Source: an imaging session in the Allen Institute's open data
# VIP interneurons in four visual areas share the mouse's movements but disagree about the screen

VIP interneurons are often described as one broadcast channel, which tells the whole cortex that the animal is alert. In this mouse they did rise together when it moved. But four neighbouring patches of visual cortex answered the screen in their own ways. Cells in primary visual cortex (V1) and the anterolateral area (AL) were silenced by gratings, yet a wide field of dots moving on a dark screen excited the very same cells. At rest, most cells in the rostrolateral area (RL) did best when that field was missing. Cells in the anteromedial area (AM) answered darkness and shared a bias for particular directions of motion. The strongest ten seconds of activity in AL came in front of a blank screen, with the wheel still.

## The circuit and the experiment

VIP cells, named for vasoactive intestinal peptide, are inhibitory neurons concentrated in the upper cortical layers. Other work has shown that they inhibit somatostatin (SST) interneurons, which inhibit pyramidal cells and also inhibit the VIP cells in return. When VIP cells win this contest, pyramidal cells are released. Large, high-contrast patterns favour the SST side (Millman et al., 2020, eLife). Locomotion favours the VIP side in darkness, but with a lit screen it can raise both (Dipoppa et al., 2018, Neuron). Most of that knowledge comes from V1 and from gratings. Only VIP cells were recorded here, so every mechanism offered below is an inference.

A male mouse, nearly seven months old, watched a screen for 69 minutes without a task, head-fixed on a wheel. The calcium indicator GCaMP6f was imaged in all four areas at once, at two depths each, between 126 and 245 µm. There were 66 distinct, active cell bodies: 22 in V1, 12 in AL, 15 in AM and 17 in RL. Activity is given as the percentage change in fluorescence from baseline (ΔF/F), averaged over an area's cells unless stated otherwise. A "response" is the rise from just before a stimulus.

Twelve minutes of small mapping stimuli came first, then two minutes each of full-screen drifting gratings with grey gaps, a grey screen and a black screen. The last 51 minutes held 2,024 trials of bright dots moving on a dark ground. A trial showed a wide field of dots, a small central patch, or both moving in different directions. All, 60% or occasionally none of the dots moved coherently; direction names assume the rig's usual convention. Gratings and dots lasted one second, with half-second gaps. The mouse ran for only 7% of the session, and the visual results describe it at rest unless stated otherwise.

## Movement recruits almost every cell

The expected result held everywhere. Of the 66 cells, 65 became more active when the wheel moved. Between rest and running, the median cell went from 4% to 24% in V1, from 7% to 47% in AL, from 6% to 28% in AM and from 10% to 58% in RL. The first gratings and the first dots each set off a burst across the areas. Both also made the mouse move within about a third of a second, so novelty and startle cannot be separated.

Beneath this shared rise the cells formed local groups. At rest in front of blank screens, pairs within an area had correlations of 0.19 to 0.31, and pairs in different areas 0.06 to 0.19. The grouping persisted during running, at 0.25 to 0.37 against 0.11 to 0.22. A shared arousal input, probably cholinergic, seems to sit on top of circuits that otherwise act fairly independently.

## Gratings silence V1 and AL, while RL recovers in the gaps

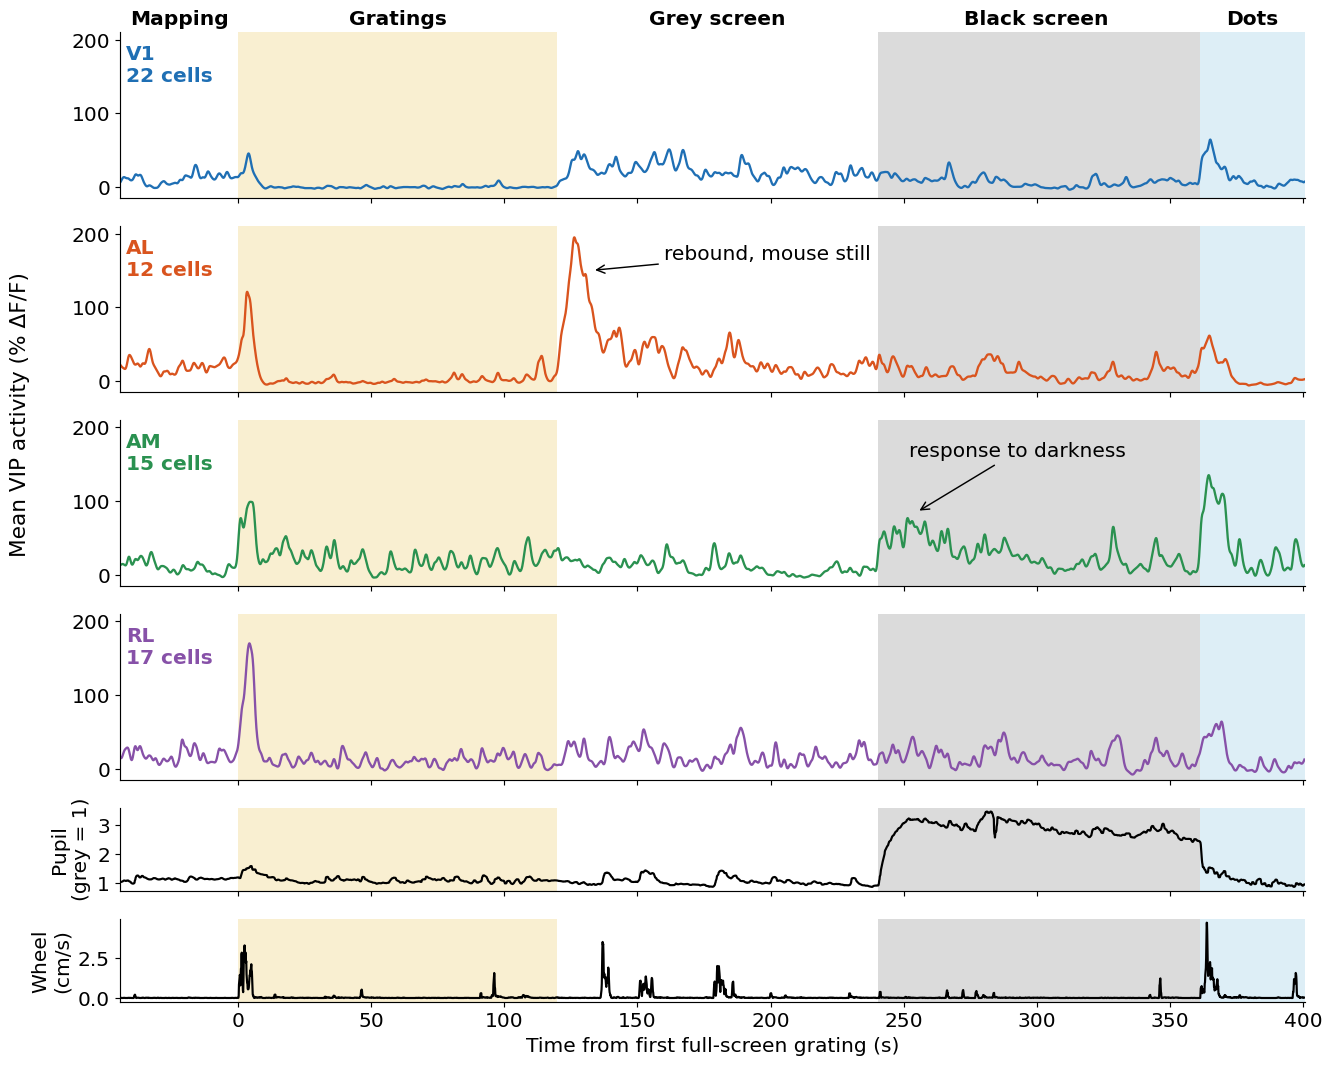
The figure follows the four populations through the changes of screen. After the opening burst, V1 and AL fell almost silent for the rest of the gratings. V1 averaged −1% during gratings and 21% on the grey screen, and AL averaged 1% and 18%. The suppression was reliable in 19 of 22 V1 cells and 11 of 12 AL cells, but in only 2 of 15 in AM and 5 of 17 in RL. Drowsiness is an unlikely cause, since the pupil was slightly wider during gratings than on grey.

RL only appears to escape. Activity fell while a grating was on in 13 of its 17 cells, and in 7 of the 15 AM cells; just one cell in the whole sample rose. In the half-second gaps the median RL cell climbed back by 9%, the median AM and AL cells by 4%, and the median V1 cell by 1%.

AM was split. Ten cells stayed nearly silent, but five were far more active than on grey, lifting the area's average to 19% against 7%. In such cells, a dip may just be the fading of a response to the previous grating's end.

Suppression by strong gratings is well known in V1 and is attributed to SST cells (Millman et al., 2020). The same brake may work in AL, RL and part of AM. In RL it would have to let go faster or act against a stronger background excitation.

## AL rebounds when the gratings end, and AM wakes in the dark

When the last grating ended, AL activity climbed for almost seven seconds to a peak of 195%, and was back to a third of that by 15 seconds. Its average over ten seconds was 147%. No other ten seconds of the session exceeded 109%, and running produced 50% on average. Nine of the 12 cells took part, with the four in the deeper plane supplying two-thirds of the total. The wheel stayed still for 17 seconds and the pupil narrowed slightly. Over the same ten seconds V1 reached only 33%, RL 27% and AM 17%.

The rise is far too slow for an ordinary response to a stimulus turning off. One guess is that two minutes of gratings wore down the inhibition holding these cells, leaving their excitation unopposed for a while. Suppression alone is not sufficient, because V1 was silenced just as thoroughly and overshot far less.

Two minutes later the screen went black, and this time AM responded. Within about a second its activity rose from a grey-screen level of 7%, and it averaged 54% over the first 25 seconds. Fourteen of its 15 cells increased, while 17 of the 22 V1 cells decreased. By the second minute AM had settled to 14%, although the pupil remained nearly three times its former width. That time course suggests an adapting input that signals dimming. Each of these transitions happened once, so they are clear observations whose repeatability is unknown.

## Dots on a dark screen excite the cells that gratings silence

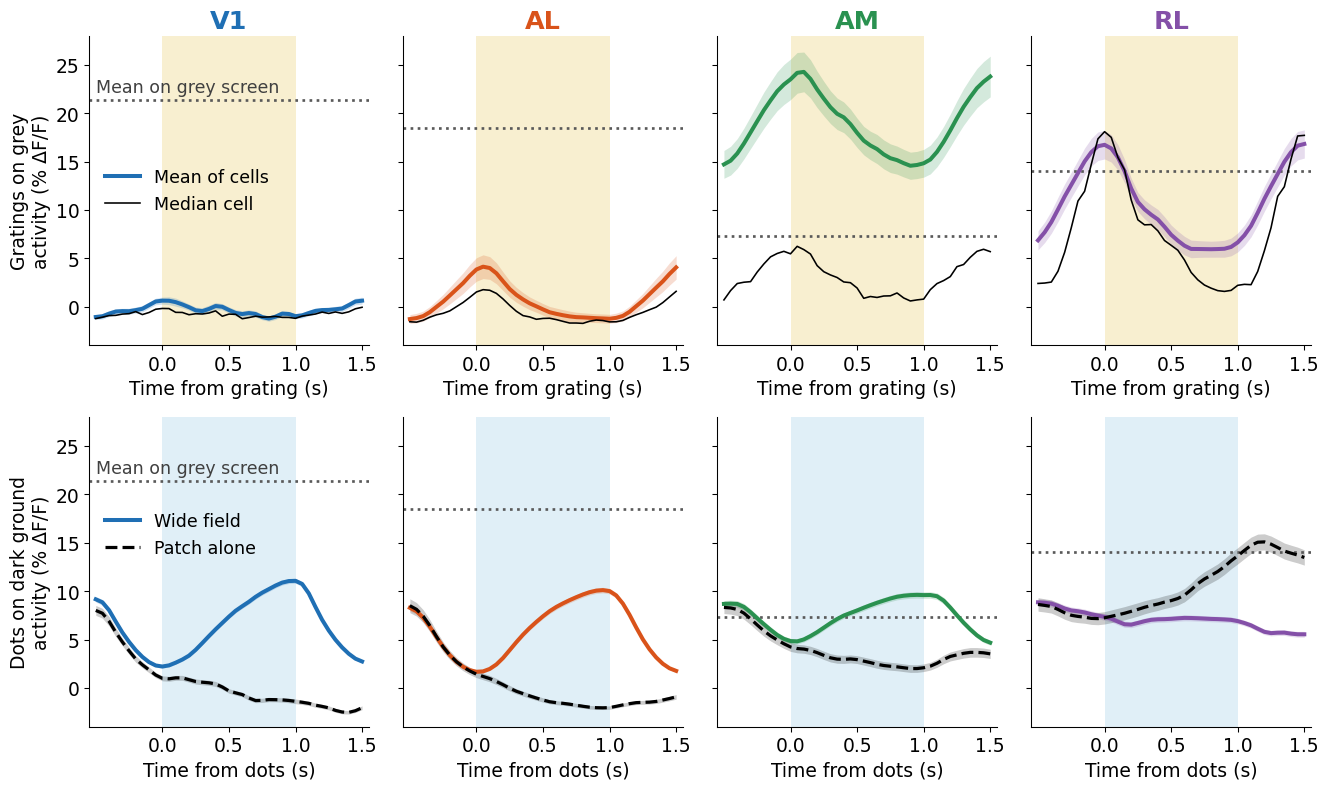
The top row shows the dip during each grating and the recovery between gratings; one cell supplies two-thirds of AM's average dip. The bottom row shows the dots. Compared with the patch alone, the wide field raised activity in all 22 V1 cells, all 12 AL cells, 13 of 15 AM cells and 4 of 17 RL cells. Responses averaged 6.0% in V1, 6.5% in AL and 3.5% in AM. They reached half their height in about 0.4 seconds and peaked as the dots ended. Of the 34 cells in V1 and AL, 30 were both suppressed by gratings and excited by dots. The excitation remained when the surrounding glow of fibres and stray screen light was fully subtracted, and in V1 and AL it was larger during running.

Much of this could be a response to light. Gratings replaced grey, whereas dots brightened a dark screen, and most V1 and AL cells preferred grey to black. Even at their peak, the dots lifted V1 to only 11% and AL to 10%, about half their levels on plain grey (dotted lines). AL responded equally whether the dots moved together or, on 32 trials, at random: 6.7% and 6.9%. Coherent motion mattered in V1, at 8.6% against 4.9%. In AM it was essential, at 5.6% against −1.3%. Direction also influenced 58 of the 66 cells, which brightness cannot explain, although it accounted for only about 2% of a typical cell's trial-to-trial variation.

Dots thus left V1 and AL more active than gratings did, but on a grey ground they too might have suppressed them. One possibility is that scattered dots recruit SST cells less well than long continuous stripes do, so that the visual excitation of VIP cells shows through. Faint gratings are known to have a similar effect (Millman et al., 2020).

## At rest, RL rises when the wide field is missing

On one trial in five only the small patch appeared. V1 and AL drifted down to their floor, but RL climbed. Eleven of its 17 cells were more active during the patch than during the wide field, a preference found in no cell elsewhere. By the half second after the patch, 13 RL cells showed it, joined by five in AM. The RL rise was about 7% and came late, reaching half height at 0.9 seconds and peaking at 1.2 seconds. The next wide field pushed activity back down by 4%.

The pupil widened by about a quarter on these darker trials, but the size of the RL rise was unrelated to the size of the dilation (correlation 0.00). The mouse moved no more often than on other trials. Dimming may contribute, since the black screen had raised the median RL cell by a comparable 5%. During running the preference vanished and RL as a whole sided with the other areas, rising 8% to the wide field and falling about 5% on the 24 patch-only trials.

The simplest reading matches RL's behaviour between gratings: at rest, wide stimuli hold these cells down, and they climb whenever the pressure lifts. Their peak of 15% was close to their 14% on the grey screen. VIP cells are known to ramp up when an expected image is omitted (Garrett et al., 2020, eLife), and the RL rise resembles that. It need not involve expectation, however. There were no completely blank dot trials, so a slow response to the patch itself remains possible.

## V1 cells read the patch when the field is present

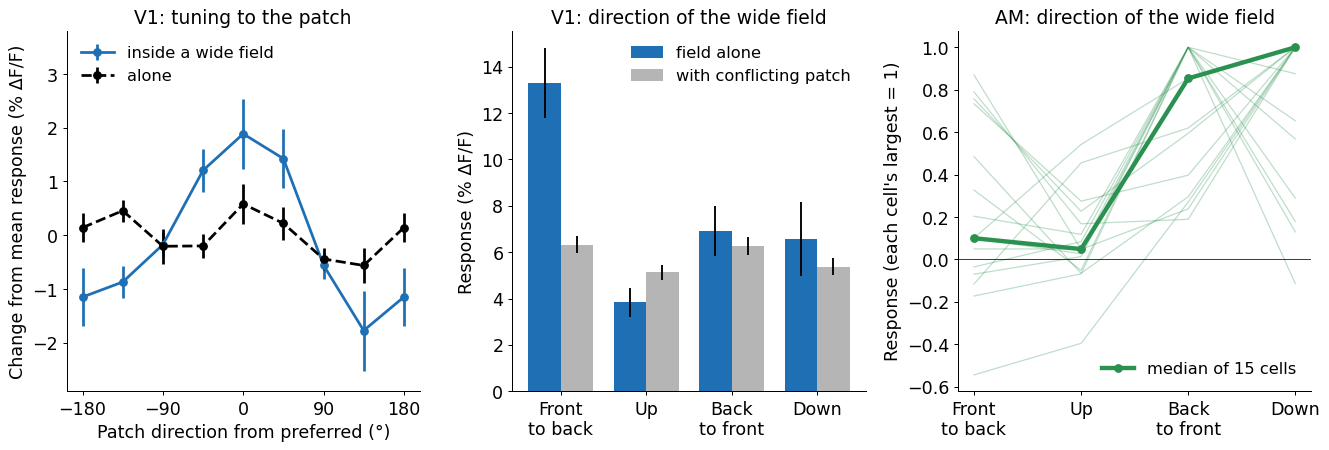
The patch alone excited none of the V1 cells. Yet when it sat inside a wide field, its direction changed the responses of 12 of the 22, and of none of the 44 cells in other areas. On trials not used to establish each cell's preference, its best and worst patch directions differed on average by 4.7% with the field and by only about 1% without it (the left panel shows the tuning). A threshold, in firing or in the calcium signal, would be enough to do this: the wide field may lift a cell off its floor, so that a weak, tuned input from the patch can count.

Conflict between patch and field did not excite these cells, as it should if they flagged objects moving against a background. The population's best stimulus was an unbroken field moving from front to back, as the world does when a mouse walks forward (middle panel). It gave a response of 13.3% over 38 trials, and a conflicting patch halved this to 6.3%. Most cells showed the drop, and it appeared in both halves of the dot period. For the other three field directions the patch made no reliable difference on average.

The patch's own direction mattered more than how far it disagreed. Inside the front-to-back field, an upward patch cut the response to 3.4%, whereas a directly opposing one left 6.7%. Upward or obliquely upward patches were the weakest inside every field.

A front-to-back preference is known for V1 VIP cells viewing faint gratings (Millman et al., 2020). Here it was far from unanimous. Among unbroken fields in the four main directions, 12 cells preferred front to back and eight the reverse. Across all wide-field trials, most of which included a patch, 12 of the 19 direction-tuned cells preferred back to front. Front-to-back preference may therefore depend on the small region that the patch covered.

## AM cells share a direction bias

Of the four main directions, all 15 AM cells responded most to a field moving either back to front (seven cells) or downward (eight; right panel above). The median responses were 3.8% and 4.5% for the favoured directions, against 0.5% for front to back and 0.3% for upward. The bias held in 14 cells in the first half of the dot period and 13 in the second. The eyes drifted slightly with the dots, but allowing for eye movement and pupil size left the bias almost unchanged. RL shared one part of it, with 14 of 17 cells favouring down over up.

Coherent motion is known to drive dorsal-stream areas, including both AM and AL, and especially cortex that views the lower visual field (Sit and Goard, 2020, Nature Communications). These AM cells mapped to the lower screen, and may pool input from a local population that is itself biased. If they disinhibit their neighbours, they would do so chiefly for coherent motion unlike the front-to-back flow of walking forward. That function is a guess.

## The AL response takes four minutes to appear, then does not fade

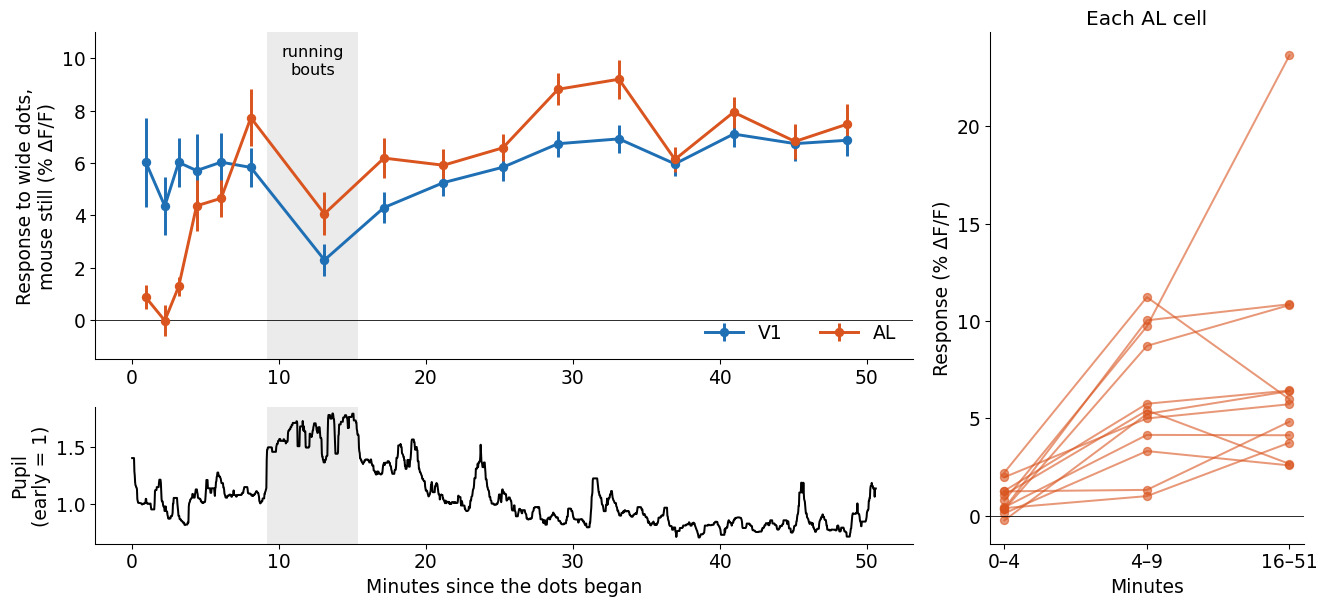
V1 responded to the dots from the start, with 5.7% in the first four minutes and 6.3% after the sixteenth. AL, once its opening burst had passed, barely responded at first. It gave 0.8% in the first four minutes, 5.9% over the next five and 7.3% later on. All 12 AL cells increased, nine of them reliably. AM moved the same way, from −0.6% to 4.0%, though less consistently across cells.

The change, another single event, came at about the time of a small fidget and a widening of the pupil, five minutes before the mouse began to run. But later trials with the same pupil size as the early ones still gave 7.9%, so arousal at that moment does not explain it. A shift of focus is also unlikely, as the median cell's resting brightness changed by only a tenth while the response appeared. Nor did a wide pupil guarantee large responses: in the pauses between running bouts, the V1 response sank to 2.3%.

The inhibition that new dots recruit in AL may slowly wear down. Alternatively, a brief arousal may have tipped the circuit into a lasting state; in brain slices, cholinergic stimulation switches some VIP cells into sustained firing, though reversibly (Goff and Goldberg, 2019, eLife). Recovery from the preceding darkness is a third possibility. The growth runs opposite to the effect of familiarity over days, which turns VIP responses to images into suppression (Garrett et al., 2020).

The previous trial mattered little. Repeating a direction did not reliably weaken the response of any cell. After a patch-only trial, V1 rose somewhat more to the next wide field, 7.2% against 5.8%, but it started lower and stayed lower, which lingering calcium could explain. Over some 1,600 presentations of the wide field, neither V1 nor AL habituated.

## What the differences mean

Five reactions chosen with hindsight, to gratings, their ending, darkness, the wide field and its direction, were enough to identify a cell's area for 53 of the 66 cells, where chance would give about 18. Each area, however, was one small field of view in one mouse, and the fields looked at different parts of the screen. Mapping stimuli depressed V1 most in a broad zone below and to one side of the screen centre, AL at the opposite edge of the mapped region and AM along its bottom. RL gave no reliable map. That only V1 read the patch may simply reflect where it was looking, and the other differences could also owe something to position in the visual field or to the mix of VIP subtypes sampled.

Whichever it is, VIP cells a short distance apart in cortex moved in opposite directions in response to the same stimulus at the same moment. Movement turns them up together. In a resting mouse, something local, either the circuit or the input it receives, appears to decide whether a given scene engages them or shuts them down.

